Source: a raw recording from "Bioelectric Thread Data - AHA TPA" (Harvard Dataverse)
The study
The authors make "bioelectric threads", fibrin threads seeded with human iPSC-derived cardiomyocytes (WTC-GCaMP6f line), meant to carry excitation between pieces of heart tissue. They test them between engineered tissues, alone under pacing, and sutured into a perfused rat heart.

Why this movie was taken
It is one of several repeated trials (unpaced, or paced at different rates or from the other tissue) on one preparation at day 2 of coupling, so trials are not independent. Two linear engineered heart tissues (upright bars) are bridged by a thread (crossbar). The left tissue is stimulated at 0.5 Hz: 4 pulses, at about 0.29, 2.29, 4.29 and 6.29 s. A stimulus does not imply a response. Left panel: raw fluorescence (voltage dye di-4-ANEPPS, per the data dictionary; gamma 0.7). Right panel: -dF/F, 0-5%, black-purple-orange-pale yellow; bright = depolarised. 409 frames of 20 ms, each averaged from 1 ms frames, 0-8.18 s, the whole recording; enlarged 3x. Scale unknown. Change is against a 2 s running baseline, lightly smoothed and damped in dim areas. Motion is not corrected, so edge flicker may be movement, and glow beside tissue scattered light. Use of a contraction blocker is not recorded.

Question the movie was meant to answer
When the left tissue is paced, where and when does the voltage signal change in the two tissues and the thread, if at all?

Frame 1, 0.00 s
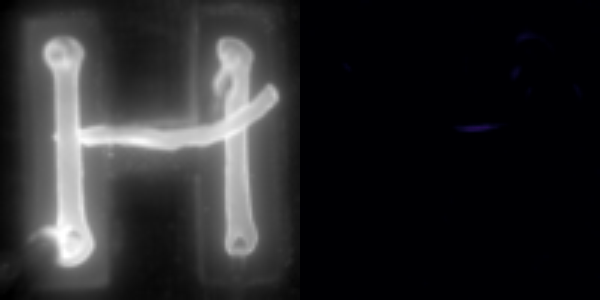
Two engineered heart tissues, each a bar anchored at both ends, are joined by a fibrin thread seeded with human iPSC-derived cardiomyocytes. The thread meets the left bar at mid-length and lies across the right bar, its free end projecting beyond it. In cardiac muscle generally, a stimulus that brings cells to threshold opens sodium channels. The resulting depolarisation passes through gap junctions to neighbouring cells, while calcium entry sustains the action potential and triggers contraction before potassium currents repolarise the membrane. Di-4-ANEPPS in the membranes reports that voltage change.

Pacing the left bar asks two things: whether its cells capture each pulse, and whether excitation can then enter the thread, travel along it and recruit the right bar. That needs living, connected myocytes along the thread and working contacts at both junctions; touching alone does not prove coupling. The fine process at the lower end of the left bar may be the electrode.

Now, about 0.29 s before the first pulse, both bars are electrically quiet, with no depolarisation filling either one. The only signal of note is a weak sliver along the thread's upper edge, probably slight movement rather than excitation, since it follows the border instead of filling the thread's width.

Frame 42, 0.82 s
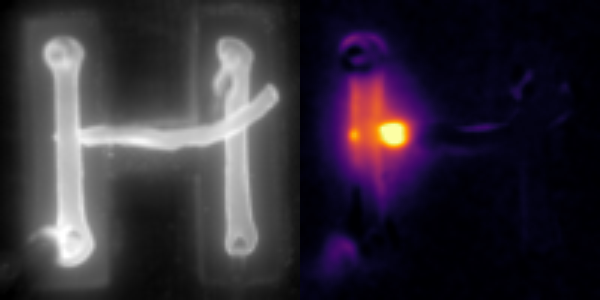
The left tissue captures the first pulse: its cells depolarise around the lower anchor within about 0.1 s of the stimulus, beside the fine process, supporting its identity as the electrode. Excitation then travels up the bar, reaching the level of the thread by 0.68 s and occupying much of the upper half by 0.82 s, presumably as each cell drives the next through gap junctions. The lower end has largely lost its signal by then, as expected when potassium currents repolarise cells behind the front.

The thread's root now gives the strongest signal. It rises abruptly at about 0.76 s, roughly 0.1 s after the wave reached this level of the bar, so thread myocytes there are probably depolarising late, delayed by a weak contact feeding current into them. A small nub on the bar's opposite margin follows about 0.04 s later and may be more thread tissue, lying across the bar. The root's lower border darkened first, but it shifts by only about 1% of the thread's width, so contraction tugging on the insertion can hardly explain so large and sharp a rise. Beyond the root, neither the thread nor the right bar shows a travelling response; the upper-edge sliver persists regardless of pacing.

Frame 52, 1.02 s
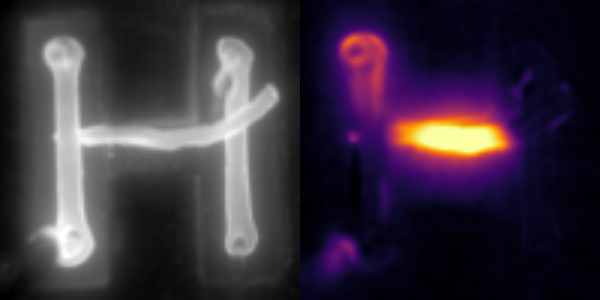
The thread myocytes conduct the beat. Excitation leaves the left junction and fills the thread's width as it advances, covering almost nine-tenths of the gap by 1.02 s. The front travels about one and a half times as fast as the wave in the left bar and is quickest in mid-span. Passively spread current would decay steeply and slow with distance. The front does neither, so the thread cells are probably regenerating the action potential one after another through gap junctions. The thread's stronger signal need not mean a larger voltage swing, since dF/F also depends on dye uptake and background, and its peak exceeds the display range.

Meanwhile the left bar's upper anchored end depolarises last, and its middle loses signal as cells repolarise. The thread's root has also begun to fade, in activation order. The right bar remains quiet, so transmission across the second junction is not yet shown.

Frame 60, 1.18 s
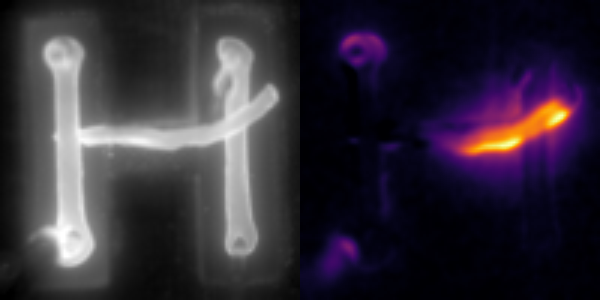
The thread myocytes carry the action potential over the right bar and almost to the thread's free end by 1.18 s, so the excitable path extends beyond the crossing. The front keeps moving all the way, reaching the bar's near edge at about 1.07 s, but travels roughly a quarter more slowly over the bar than on either side of it. The bar may be drawing current from the thread there. The signal over the bar is also weaker, probably because the bar's own fluorescence dilutes dF/F, which makes the slowing look more like a pause than it is.

Behind the front, thread cells lose signal in activation order, presumably repolarising, and the left bar's upper end is also fading. The thread's lower border stays strong while its upper part dims, which suggests contraction is now shifting it sideways and distorting the apparent recovery.

The right bar has not visibly fired. Only faint lines along its borders and glow near the crossing appear, better explained by movement or scattered light. Its cells may still respond after a junctional delay, or the thread may lie on them without adequate gap-junctional contact.

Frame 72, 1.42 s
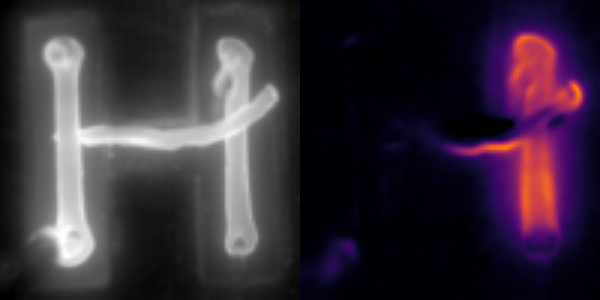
The right tissue fires, so this beat has probably crossed both junctions, about 0.95 s after the pulse. Its cells first depolarise at the thread crossing by 1.26 s, and two fronts then run steadily outward, filling the upper anchored end and nearing the lower one by 1.42 s. That origin and timing favour capture through the thread over a spontaneous beat, though one event cannot exclude coincidence.

The right bar lights up roughly 0.1 s after the thread front crosses it. A small thread feeding a thicker bar in two directions probably needs that time to charge enough cells to threshold, presumably through gap junctions at the contact.

The thread's free end, excited last by about 1.22 s, is now fading, and the left bar is nearly quiet, so its cells have largely repolarised. The thread's persistent lower rim, paired with negative signal along its upper border, fits contraction straightening the sagging thread upward rather than prolonged depolarisation.

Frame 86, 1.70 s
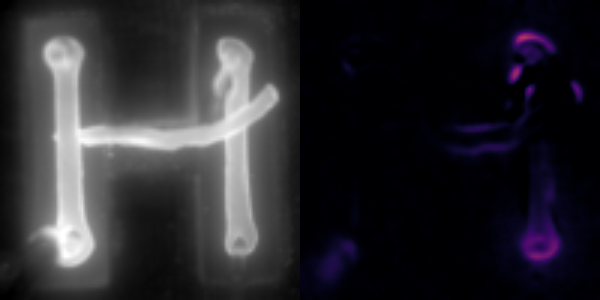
The right tissue completes its action potential and repolarises in much the order it was excited. Its lower anchored end fires last, by about 1.5 s, while cells beside the thread crossing are already losing signal; recovery then spreads outward, leaving only a weak ring at the lower end by 1.70 s. Near the crossing the signal lasts roughly 0.3 s, presumably until calcium entry wanes and potassium currents restore resting voltage, although contraction blurs the exact endpoint.

At the upper end, the lingering crescent and small flecks beside dark patches are probably displaced tissue rather than cells still depolarised. The thread's lower rim fades as its upper-edge sliver returns, which supports the earlier movement explanation: the thread is relaxing to its resting position.

The left tissue does not fire again. The wave seems to end at the bars' far ends, since the thread's cells were probably still refractory when the right bar fired. The tissues now have about 0.6 s before the second pulse, which will test whether this sequence repeats.

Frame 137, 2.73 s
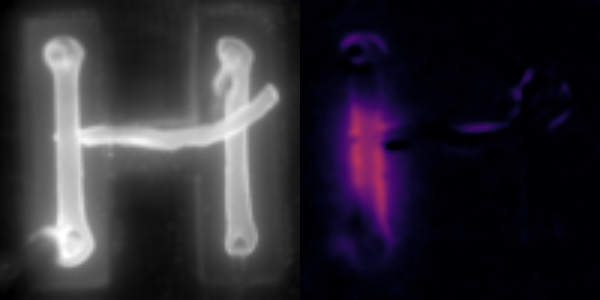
The left tissue captures the second pulse after both tissues and the thread have rested without a spontaneous beat, so its cells have recovered enough to fire again. Depolarisation restarts around the lower anchor by 2.39 s, about 0.1 s after the stimulus, climbs to just below the thread by 2.57 s and passes it by 2.73 s. Recovery follows from the same end, starting on the electrode side while the opposite margin stays depolarised. This closely repeats the first beat, pointing to a stable path through the bar.

Contraction seems to act ahead of the electrical front. The thread's root darkens along its lower border, and a crescent appears at the upper anchor, separated from the front by quiet tissue. Shortening cells below are probably pulling both places.

The thread beyond its root and the right bar have not fired. The right bar's silence since its last beat argues against a rapid rhythm of its own; a second response at the same delay would strengthen the case for coupling.

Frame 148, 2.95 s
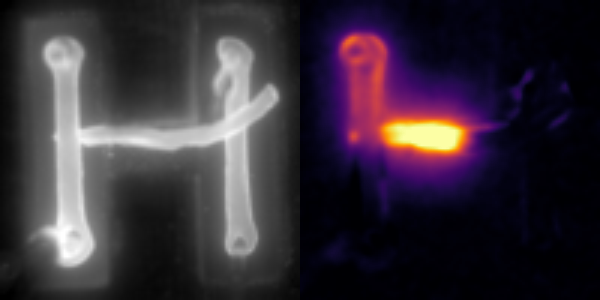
The thread's myocytes fire again, at almost the same delay after the pulse as on the first beat, so the left junction has now transmitted twice. Signal starts at the root by 2.77 s, fills its width by 2.81 s and replaces the dark lower border. It then advances without fading past the middle of the span by 2.95 s, speeding up as it leaves the junction. This again favours regenerative conduction.

The root lags the bar beside it by about 0.1 s. A thick bar should easily excite a thin thread, so sparse gap-junctional contact probably causes the wait. The nub on the bar's opposite margin has a sharp upstroke of its own, about 0.04 s after the root, so it is probably thread tissue lying across the bar and depolarising late.

The left bar's upper anchor fills by 2.91 s, well after its movement crescent appeared, while cells below the junction repolarise. The right bar has not fired.

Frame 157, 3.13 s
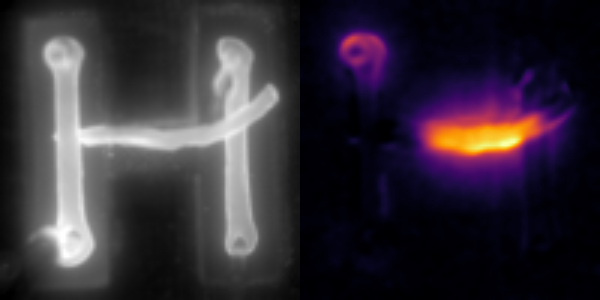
The thread myocytes carry the second beat to the right bar and begin crossing it on nearly the first beat's schedule. The front reaches the bar's near edge by about 3.07 s and extends over the crossing by 3.13 s, without stopping but somewhat more slowly than in mid-span. Because the slowing recurs at the same place, it reflects a fixed property there. The bar may be loading the thread, while its own fluorescence probably makes the thread's signal look weaker over it. The thin streak toward the free end follows a border that already flickered, so it does not yet prove the tip has fired.

Cells at the root lose signal by about 3.0 s, roughly 0.25 s after activation, and recovery follows the front along the thread. The root then falls below baseline while the lower border farther along stays strong, so contraction is probably distorting apparent repolarisation again. The left bar keeps signal mainly at its late-activated upper anchor. The right bar itself has not fired.

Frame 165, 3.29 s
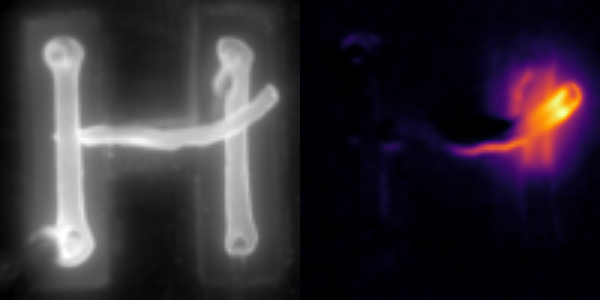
The right tissue fires again, at nearly the same delay after the pulse as on the first beat (about 0.95 s). Its cells light up at the thread crossing by 3.27 s and excitation is spreading both ways along the bar by 3.29 s. A second response with matching timing and origin makes a coincidental spontaneous beat much less likely, so the thread is probably pacing this bar.

The thread's free end fills by 3.23 s, just as the bar begins to respond, confirming that its tip conducts. The bar again lags the passing front by about 0.1 s, while the thread over it stays depolarised. That sustained plateau probably feeds current through the contact long enough to bring the thicker tissue to threshold. The bar's side lobe glows faintly beforehand, probably from scattered light, but its own upstroke comes slightly after that of cells at the crossing, as part of the spread into the upper arm.

The left bar's upper anchor has largely repolarised. Along the mid-thread, the upper border turns negative while a lower rim persists, repeating the contraction-related shift.

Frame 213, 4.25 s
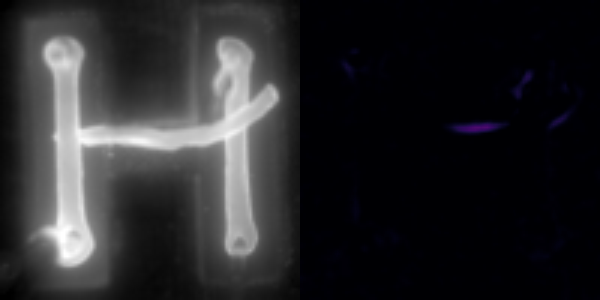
The right tissue finishes its second beat, then the whole preparation rests until just before the third pulse. Its two fronts reach the upper end and approach the lower anchor by 3.45 s; the lower anchor, farther from the crossing, fills by about 3.5 s. Cells beside the crossing lose signal by about 3.6 s, and most of the bar is quiet by 3.77 s, so recovery again follows activation. The remaining flecks and end crescents, which fade by about 4.1 s, are probably tissue relaxing after contraction.

The thread over the crossing has largely lost signal by 3.45 s while bar cells on both sides remain depolarised, yet no wave returns toward the left tissue. Thread cells are probably still refractory, so each pulse yields one beat per tissue.

The thread's upper sliver returns and stays steady through rest, probably because the running baseline includes its contracted position. With no spontaneous beats intervening, the third pulse again meets rested tissue.

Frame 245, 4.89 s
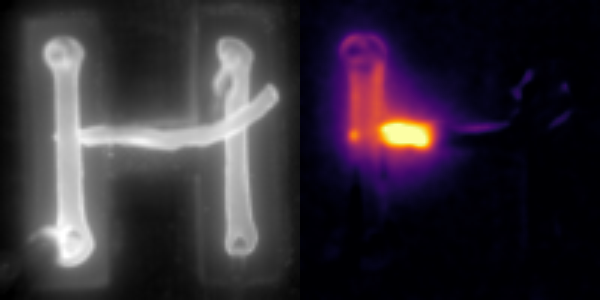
The left tissue captures the third pulse and passes it into the thread, so the left junction has now transmitted on three consecutive beats. Its cells begin depolarising just above the lower anchor by 4.35 s. By 4.47 s the electrode-side margin leads, but the front evens out across the bar as it climbs, probably because gap junctions also spread current sideways. It reaches the thread by 4.67 s and the upper anchor by 4.89 s, while cells near the electrode recover first.

The root again waits about 0.1 s, lighting up by 4.79 s. Before that, its lower border darkens and its upper border brightens, as expected if contracting cells below pull it downward. The small nub on the bar's opposite margin also darkens first, then brightens just after the root, supporting the idea that it is thread tissue firing late. By 4.89 s the thread's front is roughly a third of the way across the gap. The right bar has not fired.

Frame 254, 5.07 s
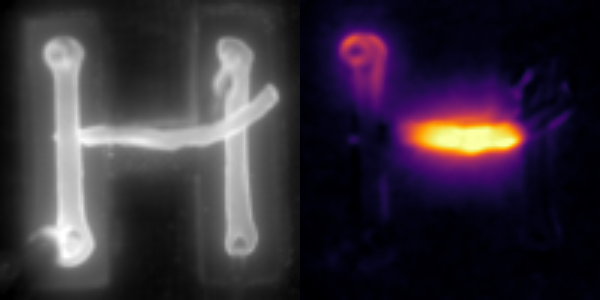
The thread's myocytes carry the third beat across the whole gap, keeping the schedule of the earlier ones. The front keeps moving throughout, reaching the right bar's near edge by about 5.05 to 5.07 s, roughly 0.77 s after the pulse. Its signal declines by about a quarter on the way, mostly near the right bar, too little for passive spread and partly explicable by changing background. Three such passages on nearly the same delay point to a stable, regenerative path rather than chance.

Root cells fade from about 4.95 s and are near or below baseline by 5.07 s, so they recover about as the front arrives at the far end. The excited stretch therefore covers most of the gap, which probably leaves refractory cells behind the front and helps keep the wave one-way, though contraction may exaggerate the recovery. The nub on the left bar's opposite margin fades along with the root, further supporting late-firing thread tissue.

In the left bar, the upper anchor fills by about 4.95 s and is the last part to retain signal as recovery climbs. The right bar has not fired; its faint border lines are probably movement as the thread contracts.

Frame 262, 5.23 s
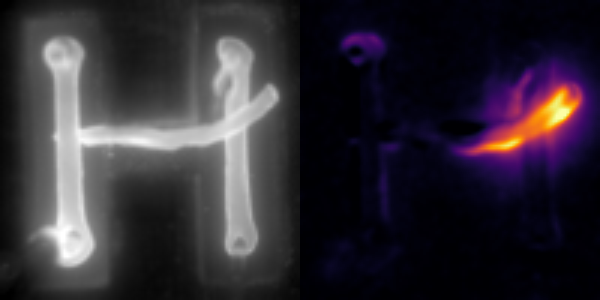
The thread's myocytes carry the third beat over the right bar to the free end, about 0.93 s after the pulse and on the same schedule as before. The front again moves more slowly over the bar than beyond it, without stopping, and has nearly filled the tip by 5.23 s. The thread over the bar gives a weaker signal than the stretches on either side. This suggests that fluorescence from the underlying bar dilutes dF/F and partly hides the front, although current drawn into the bar could also blunt the local action potential.

Behind the front, thread cells lose signal in activation order, but the upper border's drop below baseline by 5.21 s beside a persistent lower rim again indicates contraction. The left bar's upper anchor is nearly recovered.

The right bar is at most starting to fire: cells bordering the crossing are just beginning their upstroke, still mixed with glow from the thread. The side lobe's faint brightening is more likely scattered light or movement.

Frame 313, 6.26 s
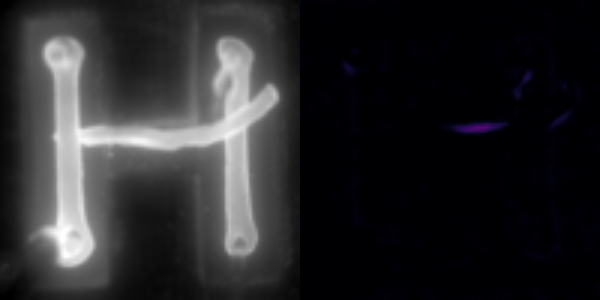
The right tissue fires a third time, starting beside the crossing about 0.95 s after the pulse, so each of the three pulses has now been followed by one beat in the left bar, the thread and the right bar. By 5.41 s, about 1.12 s after the pulse, its cells are depolarised on both sides of the crossing, from the upper end almost to the lower anchor. The first beat had reached the same stage at that delay. Such constant timing makes independent beating very unlikely, though pulses 2 s apart give the junctions ample recovery and do not test how fast they can follow.

The lower anchor fills by about 5.5 s. It is still depolarised at 5.59 s, when the shorter upper arm is already recovering, and keeps a weak ring at 5.73 s. Potassium currents have presumably restored resting voltage there soon after. Flecks around the side lobe and thread tip outlast the bar's signal beside dark patches, so they are probably relaxing tissue. No wave returns leftward, and nothing fires spontaneously before the fourth pulse.

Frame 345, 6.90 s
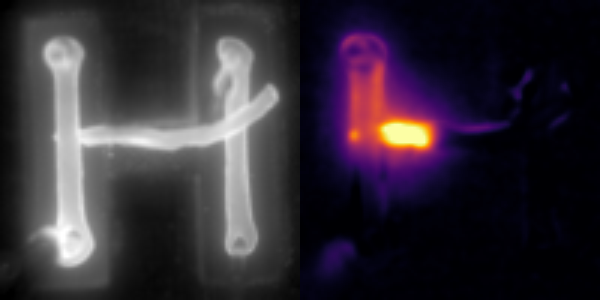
The left tissue captures the fourth pulse and again excites the thread, so this junction has now transmitted on all four beats. Its cells first depolarise around the lower anchor by 6.36 s, less than 0.1 s after the stimulus. The electrode-side margin leads at 6.48 s, the front evens out by 6.58 s, and excitation reaches the thread's level by about 6.68 s. The root lights up by 6.80 s, and by 6.90 s thread cells are depolarised about a third of the way across, the same stage as the third beat at this delay. The unchanged timing shows no sign of fatigue at this slow rate.

The bar's wave passes the junction without stalling and has nearly filled the upper anchor by 6.90 s, probably because a thin thread draws little current from thicker muscle. Cells below are repolarising. The diffuse patch by the electrode, outside the bar, drifts slowly through the recording without following the beats, so it reports neither excitation nor contraction of this tissue. The right bar has not fired.

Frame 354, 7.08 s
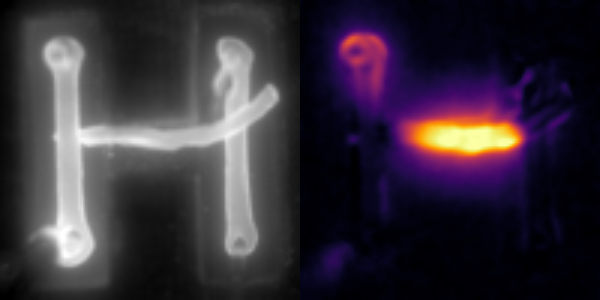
The thread's myocytes carry the fourth beat across the gap, reaching the right bar's near edge by about 7.06 s, some 0.77 s after the pulse, as on the third beat. The front stays strong until then and is still advancing onto the bar at 7.08 s, though more slowly than in mid-span, as on the earlier beats.

The excited stretch has a sharp leading edge and a graded tail. This fits a fast upstroke, probably carried by sodium current, followed by slower repolarisation as calcium current wanes and potassium current grows, though movement may distort the tail. The root starts losing signal by 6.98 s and is near or below baseline by 7.08 s, while the nub fades over the same period.

The left bar's upper anchor fills by about 6.96 s. Recovery climbs toward it, with the thread-side margin lagging, perhaps because the electrode-side margin led activation lower down. The right bar has not fired.

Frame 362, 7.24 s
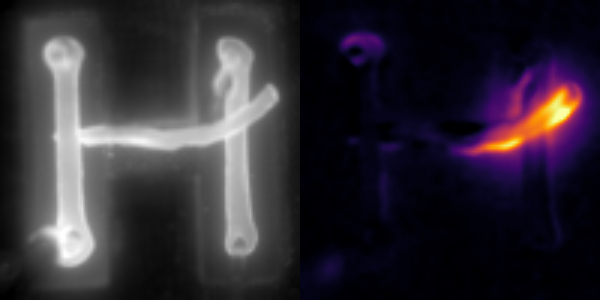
The thread's myocytes carry the fourth beat over the right bar to the free end, so the thread has now conducted all four beats along its full length. The front is at the bar's near edge by about 7.08 s, partway across by 7.14 s and fills most of the tip by 7.24 s, about 0.95 s after the pulse. It slows modestly over the bar but does not stop. Excitation should stop at the tip, where no further cells remain to be recruited.

The thread's signal rises again beyond the bar, to about its strength just before it, so its cells still fire vigorously after the crossing. Scattered glow beside the thread is also weaker over the bar, which supports dilution by the bar's own fluorescence, although current drawn into the bar remains possible.

Mid-thread cells lose signal in activation order, while the upper border's fall below baseline beside a persistent lower rim again points to contraction. The left bar's upper anchor is nearly recovered. Right-bar cells bordering the crossing are at most starting their upstroke; its side lobe brightens only ambiguously.

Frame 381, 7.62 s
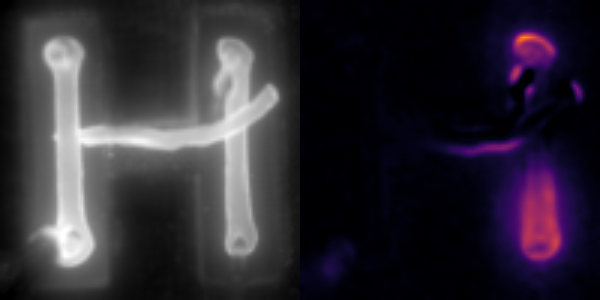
The right tissue fires a fourth time, completing one response per pulse at both junctions in this recording. Its cells are depolarised on both sides of the crossing by 7.30 s, about 1 s after the stimulus, as on earlier beats. The fronts fill the shorter upper arm by 7.42 s and most of the lower anchor by 7.50 s. Four matched responses starting at the crossing strongly support pacing through the thread, though cutting it would be the direct test.

For a moment nearly the whole lower arm is depolarised together, because its action potential outlasts the front's trip to the anchor. Cells beside the crossing then recover first, and by 7.62 s recovery is spreading down the arm, presumably as potassium currents outweigh fading calcium current.

The thread's tip loses most of its signal by 7.50 s. Its lingering rim, the mid-thread lower border and the flecks beside dark patches at the side lobe are again probably contraction-related displacement. The left tissue is quiet, with no returning wave.

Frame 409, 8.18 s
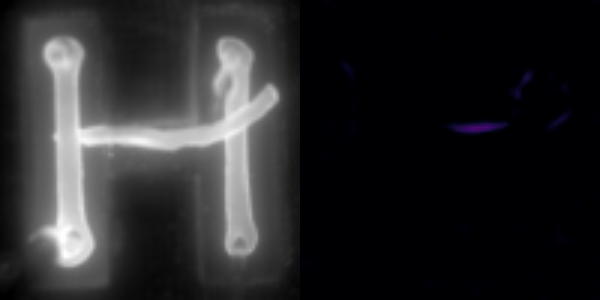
The right tissue completes its fourth beat, and the preparation returns to rest. Its last-fired cells, at the lower anchor, keep only a weak ring at 7.72 s and have largely repolarised by 7.80 s, roughly 0.3 s after firing, as potassium currents presumably restore resting voltage.

Mechanical recovery lags behind. End crescents and flecks at the side lobe and thread tip persist after the bar's signal has gone, mostly fading by about 8.0 s, while the thread's lower rim gives way to its steady upper sliver. Muscle generally relaxes only once calcium is pumped back into its stores and myosin lets go of actin, so this delay fits tissue easing back to resting length.

No wave returns to the left tissue and nothing fires spontaneously before the recording ends. Across four pulses, excitation always ran from left bar through thread to right bar, with stable delays. Faster following and right-to-left conduction remain untested here.

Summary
Cardiomyocytes in each bar and in the thread conduct action potentials, probably through gap junctions, with recovery following activation. Each pulse (0.29, 2.29, 4.29, 6.29 s) starts depolarisation around the left bar's lower anchor about 0.1 s later. The wave climbs the bar, reaches the thread's level after about 0.4 s, and enters the thread root just under 0.5 s after the pulse. Thread myocytes carry it about one and a half times as fast as the left bar does, to the right bar's edge by about 0.77 s and to the free end by about 0.93 s; its signal falls by only about a quarter across the gap. The right bar fires about 0.95 s after each pulse (near 1.24, 3.24, 5.24 and 7.24 s), starting at the crossing and spreading both ways; its lower anchor fires last, near 1.18 s. Near the crossing the signal lasts roughly 0.3 s. Along the thread, delays repeat to within about 0.01 s. No wave returned, and no spontaneous beat appeared in the rests around 0.00, 4.25, 6.26 and 8.18 s.

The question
When the left bar is paced, voltage signal appears in all three parts, in the order left bar, thread, right bar, once per pulse. The left bar responds from about 0.1 s, the thread from just under 0.5 s and the right bar at about 0.95 s. The movie answers where and when clearly. For the first beat, see 0.82 s (left bar), 1.02 and 1.18 s (thread) and 1.42 s (right bar); 3.29, 5.41 and 7.30 s show the later right-bar responses. That the thread causes them is strongly supported but not proven without cutting it. An unpaced trial of this preparation helps: it beats spontaneously from the left bar, and the right bar fires only after each thread beat. Exact repolarisation times are only partly answered because movement distorts them.

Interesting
Both junctions cost about 0.1 s, although thick muscle should excite a thin thread easily. When the other bar is paced in a companion trial, excitation crosses in reverse with similar delays at both junctions, so unequal load alone is a poor explanation and sparse gap-junctional contact is more likely. At 1.5 Hz in another trial the left bar follows every pulse but the thread only every second one, so this entrance is the weak point, through poor contact or slow thread recovery. Limited coupling can even help a small source drive a large sink (PMC4217357). The delays are fairly certain, the cause is not. Connexin-43 staining and stepped pacing rates would test this.

The thread's front slows by roughly a quarter over the right bar on all four beats, without stopping, and its signal weakens there. The bar's own fluorescence probably explains the weaker signal, and current drawn into the bar could explain the slowing. The pattern is moderately certain. Ratiometric dye, microelectrodes, or a dyed but uncoupled bar beneath the thread would separate them.

The thread's upper border falls below baseline while its lower rim persists, because its right half shifts upward by about 2% of its width, most about 1.1 s after each pulse. The shift appears to begin before the right bar fires, so the thread's own myocytes probably pull. I am confident it moves, less so of what pulls it. Blebbistatin with motion tracking, and force measurement on an isolated paced thread, would tell.

